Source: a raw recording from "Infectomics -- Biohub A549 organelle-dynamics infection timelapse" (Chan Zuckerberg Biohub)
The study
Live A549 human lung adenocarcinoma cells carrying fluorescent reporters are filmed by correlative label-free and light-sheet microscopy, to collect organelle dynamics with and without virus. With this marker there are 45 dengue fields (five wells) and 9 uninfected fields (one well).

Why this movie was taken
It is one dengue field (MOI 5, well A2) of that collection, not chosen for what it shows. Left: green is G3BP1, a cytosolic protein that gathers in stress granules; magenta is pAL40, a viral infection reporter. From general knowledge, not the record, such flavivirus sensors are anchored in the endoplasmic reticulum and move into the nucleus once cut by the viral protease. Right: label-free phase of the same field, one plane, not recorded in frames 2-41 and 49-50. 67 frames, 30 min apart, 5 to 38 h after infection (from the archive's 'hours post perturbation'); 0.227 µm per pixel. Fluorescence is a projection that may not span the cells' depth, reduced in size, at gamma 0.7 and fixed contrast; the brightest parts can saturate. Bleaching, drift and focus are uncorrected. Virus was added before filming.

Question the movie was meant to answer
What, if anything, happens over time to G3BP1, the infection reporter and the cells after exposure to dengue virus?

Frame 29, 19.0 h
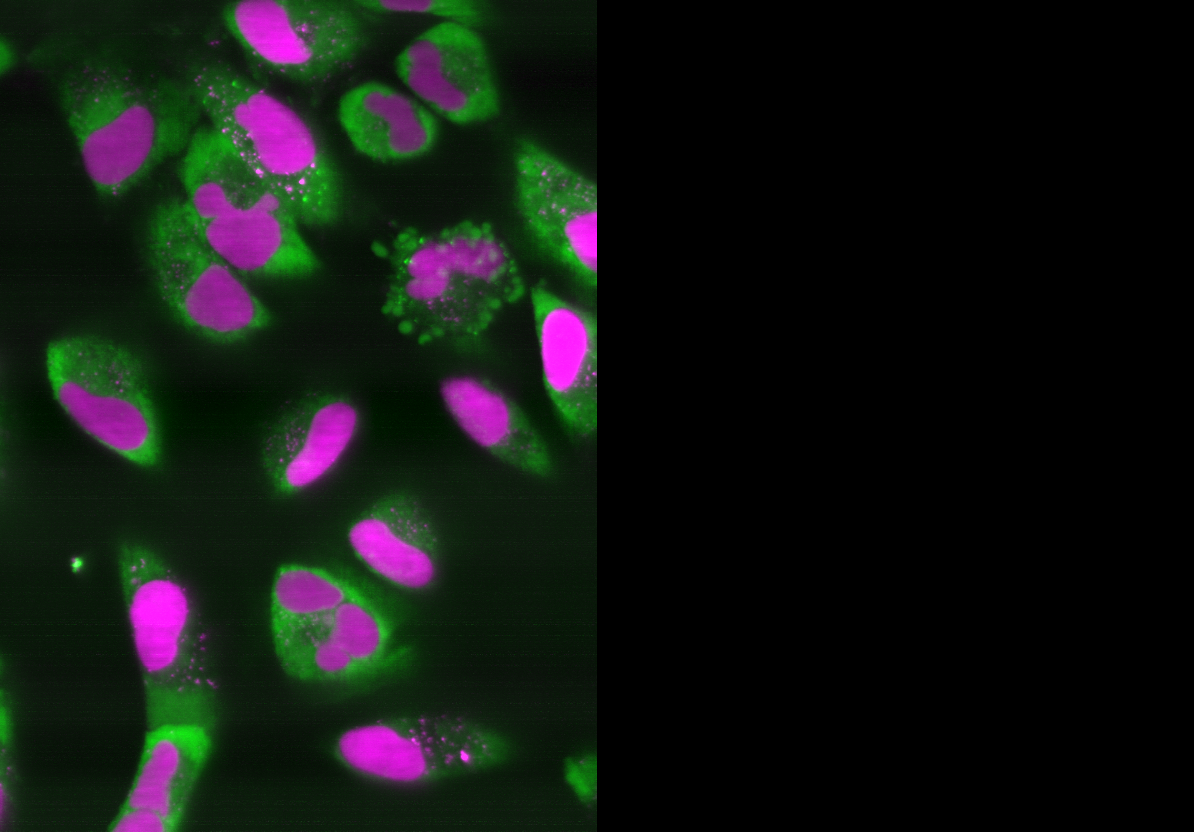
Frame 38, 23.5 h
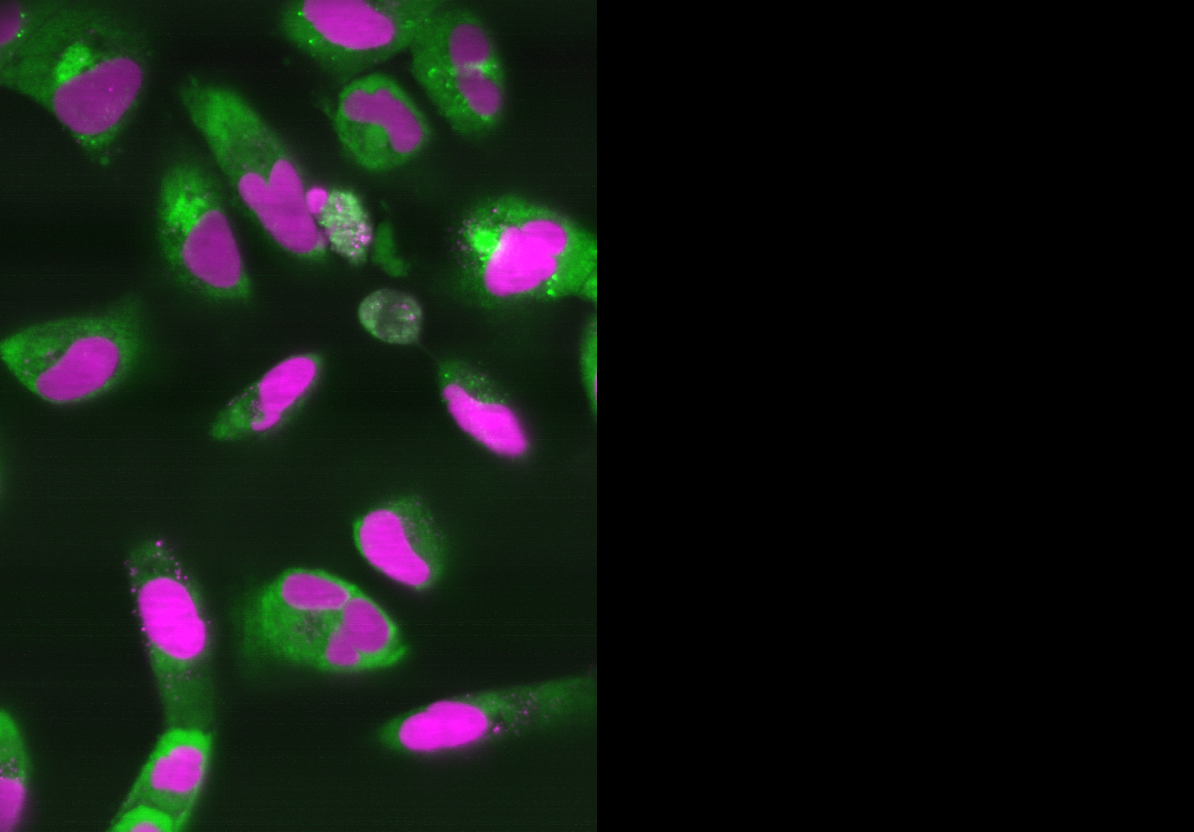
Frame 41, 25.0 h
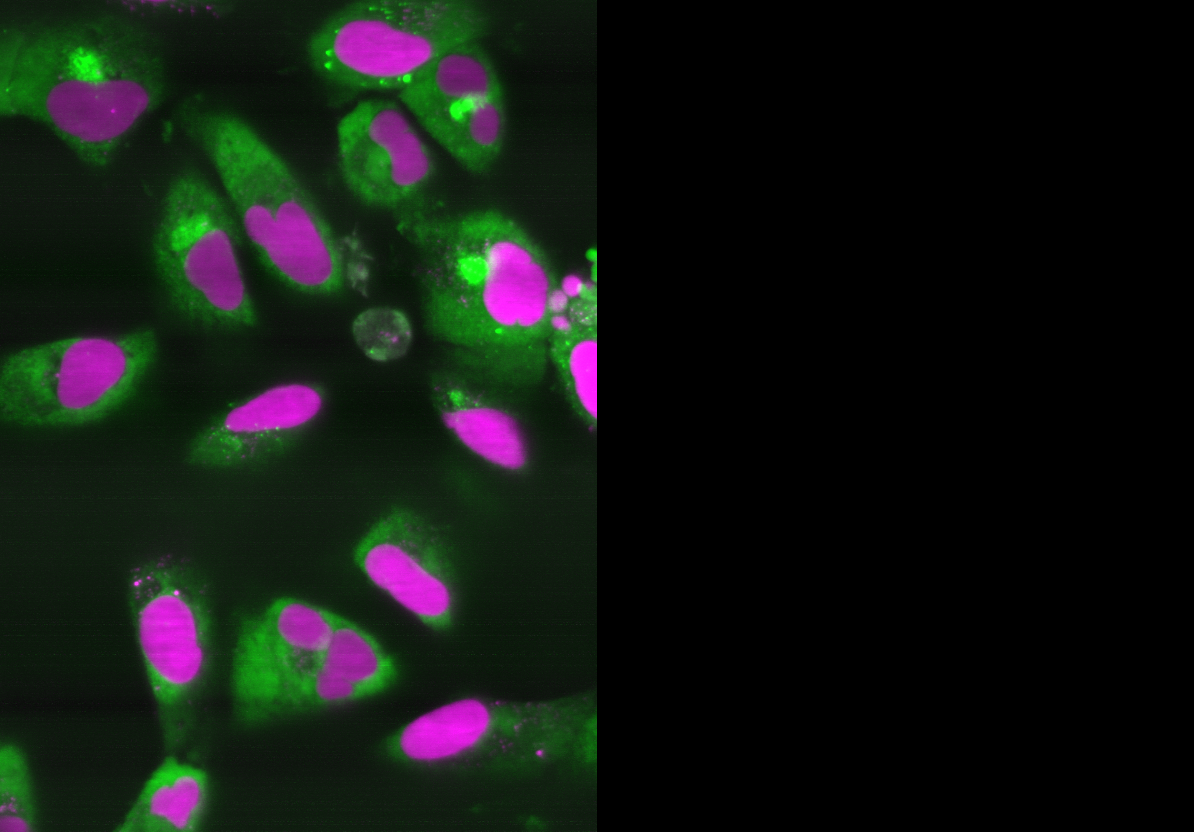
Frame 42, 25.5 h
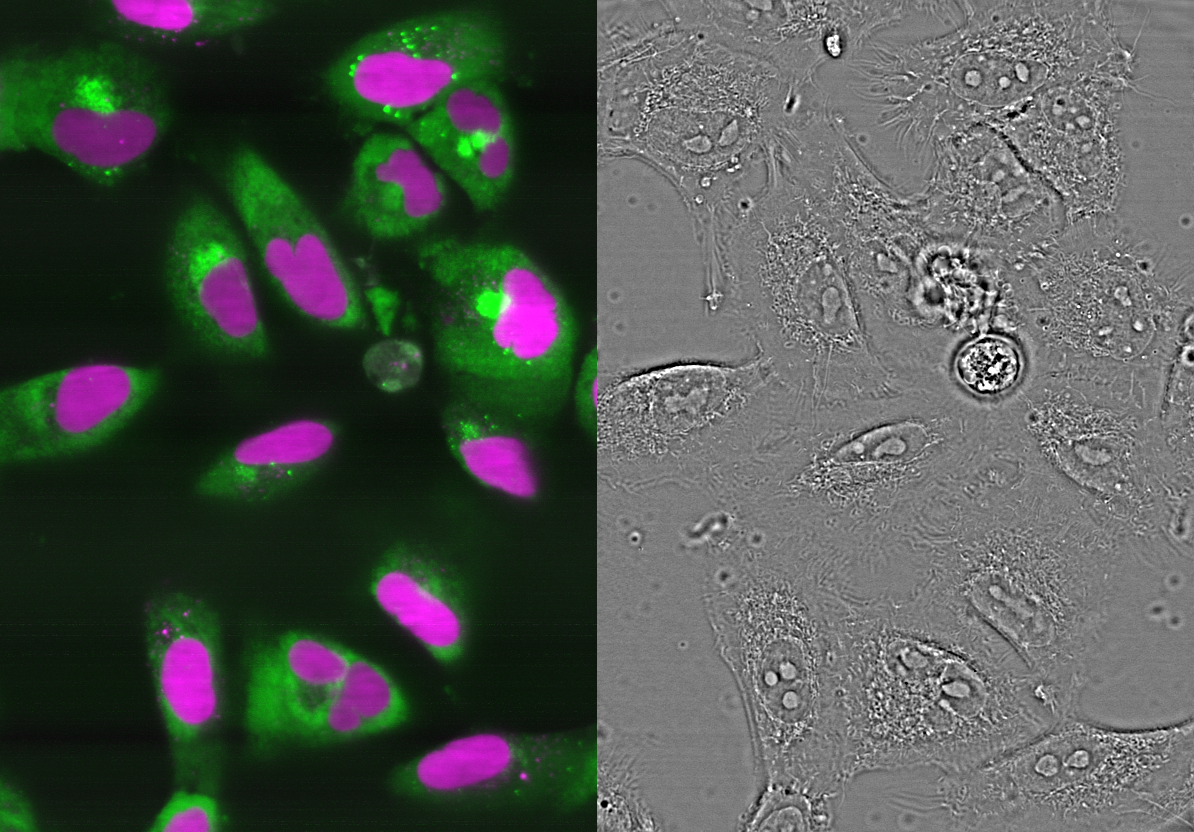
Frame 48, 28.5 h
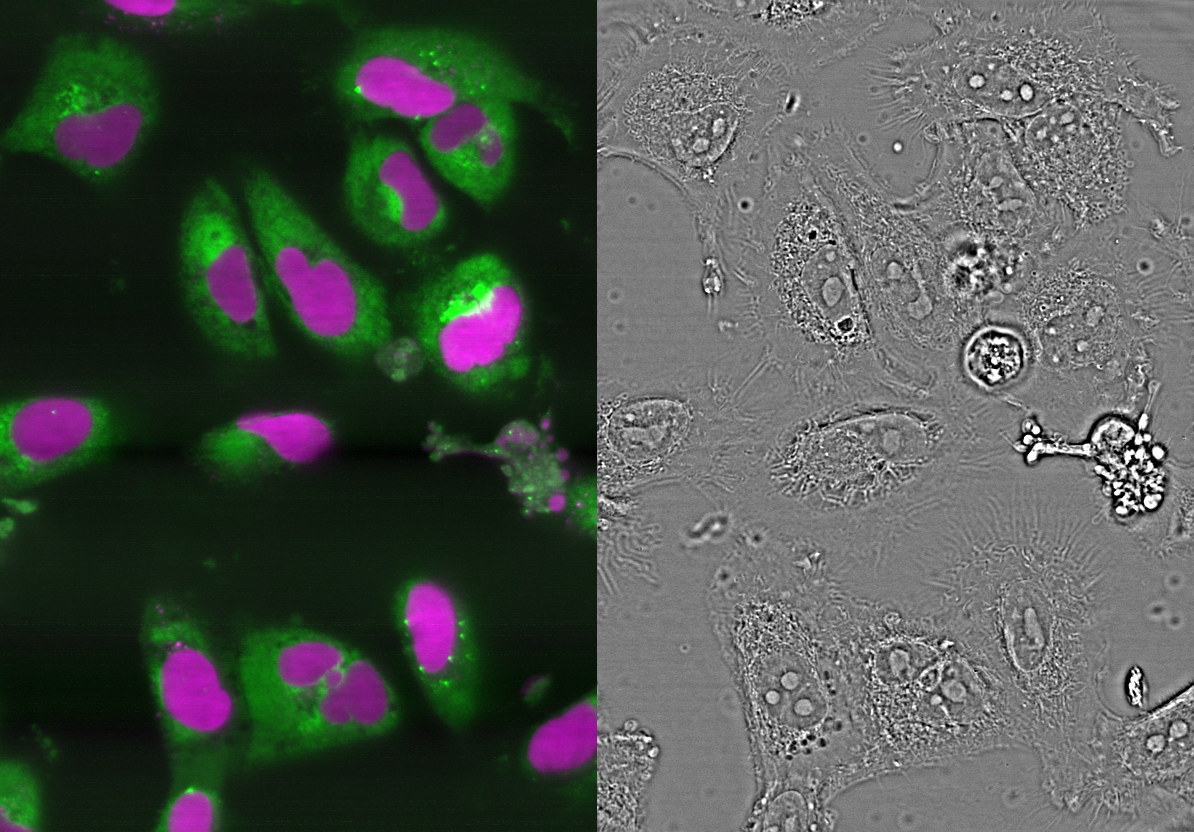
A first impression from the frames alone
Discrete G3BP1 foci disappear and return in the same cell while nuclear pAL40 stays high. Seen: the upper cell has foci at 16 h, none at 16.5 h, foci again from 18.5 h, and dies at 22 h. The lower cell builds foci by 27.5 h, loses them by 30.5 h and regains many at 34 h. Neighbours do not change in step. Known: stress granules can oscillate as eIF2alpha phosphorylation rises and falls, and dengue is reported to restrain granules. Inference: intermittent translation stalling in single infected cells. Thirty-minute sampling may hide faster cycles.

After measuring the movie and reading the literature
G3BP1 granules come and go in dengue-infected cells
In at least six lung cells exposed to dengue virus, small clumps of the protein G3BP1 appeared, dropped out of view for about one and a half to four hours or more, and appeared again, although whether they dissolved or left the imaged depth was not tested with depth-resolved images.

Two tests this claim needs could not be run: depth-resolved images to show that vanished granules are gone everywhere in the cell, and any readout of translation or eIF2alpha. What follows is loss and return of visible foci; the cause is untested.

G3BP1 is spread through the cytoplasm until stalled messages gather it into granules. In the upper cell, 18 foci at 16.0 h give way to none for four frames, return at 18.5 h (9 falling to 2) and are gone again by 21 h, before the cell blebs apart at 22 h. Its first episode is one frame. In the lower cell, none at 25.5 h become 9-16 at 26-28 h, 0-1 at 30.5-32 h, and 21-22 at 34-34.5 h, persisting to the end.

Four more clear cells occur in the B1 and B2 fields and none of three inspected in A3. In all, 6 cells: 5 of 77 scored tracks plus the upper cell. An automatic rule flagged 33 of 77, but of 17 inspected 11 were not upheld, so 5 is a minimum and no prevalence follows. Two uninfected fields from one well have no foci above background, tested at field level only.

Could the projection make this? Gamma and fixed contrast cannot remove foci selectively. Incomplete depth and downsizing could. Against that, the reporter's nuclear edge is about equally sharp with and without foci, the upper cell's magenta puncta remain, and the left-hand neighbour gains 12-25 foci while the lower cell has almost none. For it, the lower cell's green edge contrast falls during the gap, and the upper cell's mean green rises over its gap. I put real disassembly at about 80%.

Two corrections: nuclear pAL40 more than halves in the lower cell (0.85 to 0.34), though it stays nuclear and other fields dim too; and its foci start at 26 h.

The reader's reading, intermittent translation stalling, goes beyond the movie. Roth et al. report that dengue represses translation independently of granules. Two episodes show recurrence, not rhythm, and the second wave accompanies vacuolation, so triggers may differ.

The record has no paper and reports nothing on this. The nearest paper opened, Roth et al., says earlier work saw few, sporadically oscillating granules with dengue in Huh7. Left as new is the lung cell type and the protease reporter in the same cell; a 2015 paper titled on dengue-induced G3BP1 granules in lung cells could not be read. A new case of a known kind.

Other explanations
1) Foci leave the imaged depth, or become too small to resolve after projection and downsizing (about 14%). For: the projection may not span the cell, cells move and change shape, and green edge contrast falls in the lower cell's gap. Against: nearly all foci vanish together for 4 frames in each named cell, reporter edge sharpness is steady, magenta puncta remain in the upper cell, and the neighbour gains foci in the same frames. Not excluded. 2) Bleed-through of reporter puncta (<2%). Against: at most 1 coincident focus per frame in the named cells; controls have many magenta puncta and no green foci. 3) Field-wide focus, exposure or phase-light artefact (<3%). For: lower-cell foci start at frame 43, just after phase recording resumes at 42. Against: other cells have foci before 42, and the control with nearly the same gap has none. 4) Different granule kinds in the two episodes, such as stress granules and then RNase L-dependent bodies or pre-death condensates (about 15% for the lower cell, a variant of real loss and return). For: vacuoles in phase from about frame 57, before the second wave. Against: foci look alike; composition unknown. 5) Tracking swap (<3% in the named cells). Against: continuous montages.

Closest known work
Nearest opened: PMC5225315 (Roth 2017, mBio; passages read). It says of earlier work that 'infection of Huh7 cells with DENV induced few sporadically oscillating SGs', then finds none detectable with eIF3B in DENV-infected Huh7 and reports suppressed granules and eIF2alpha phosphorylation, with translation repressed independently. Same: dengue and sporadic oscillating granules. Left as new: A549 cells, a protease reporter in the same live cell, and timed episodes in 6 cells. PMC3873964 (Ruggieri 2012, 'Dynamic oscillation of translation and stress granule formation mark the cellular response to virus infection'): tried, not in the open collection; title from Roth's reference list. Same in title: granule oscillation in virus infection. That it was live imaging, mainly of hepatitis C virus, is memory, not checked. Xia 2015, Arch Virol, 'Dengue virus infection induces formation of G3BP1 granules in human lung epithelial cells': title only, in the references of PMC6513825; not found in the open collection. Same marker, virus and tissue by title; whether loss and return was seen is unknown, which limits any novelty. PMC6513825 (review; passages read): HCV and GADD34-PP1, dengue inhibition strategies. PMC7008361 (RNase L-dependent bodies; abstract opening only, not opened): alternative identity. PMC6613768 (Zika; abstract opening only, not opened): flaviviruses limit granules.

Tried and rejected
A first spot detector (median-background contrast) marked nuclear and cell edges and was dropped for a Hessian blob detector. The first whole-field spot density did not separate the groups cleanly: control A1_000000 rose to 4.1 per 1e4 px late. Eroding the mask, raising the threshold and removing magenta-coincident spots gave the separation quoted; that filter was chosen after seeing the first result. A first multi-movie tracking run returned nothing and was rewritten. Automatic flags (33 of 77 tracks) are not used as prevalence: 11 of 17 inspected were not upheld, namely main 70 and 87; other2 114 and 115; other4 69, 87, 110 and 145; other5 10, 37 and 50. Some of these (other2 114, other4 110) have a one-frame first episode and are weak rather than plainly false. My earlier statement that main cell 13 was false by eye is withdrawn: it was not inspected. Green edge contrast as a focus measure came out against the reading and is reported. Green saturation was not measured.

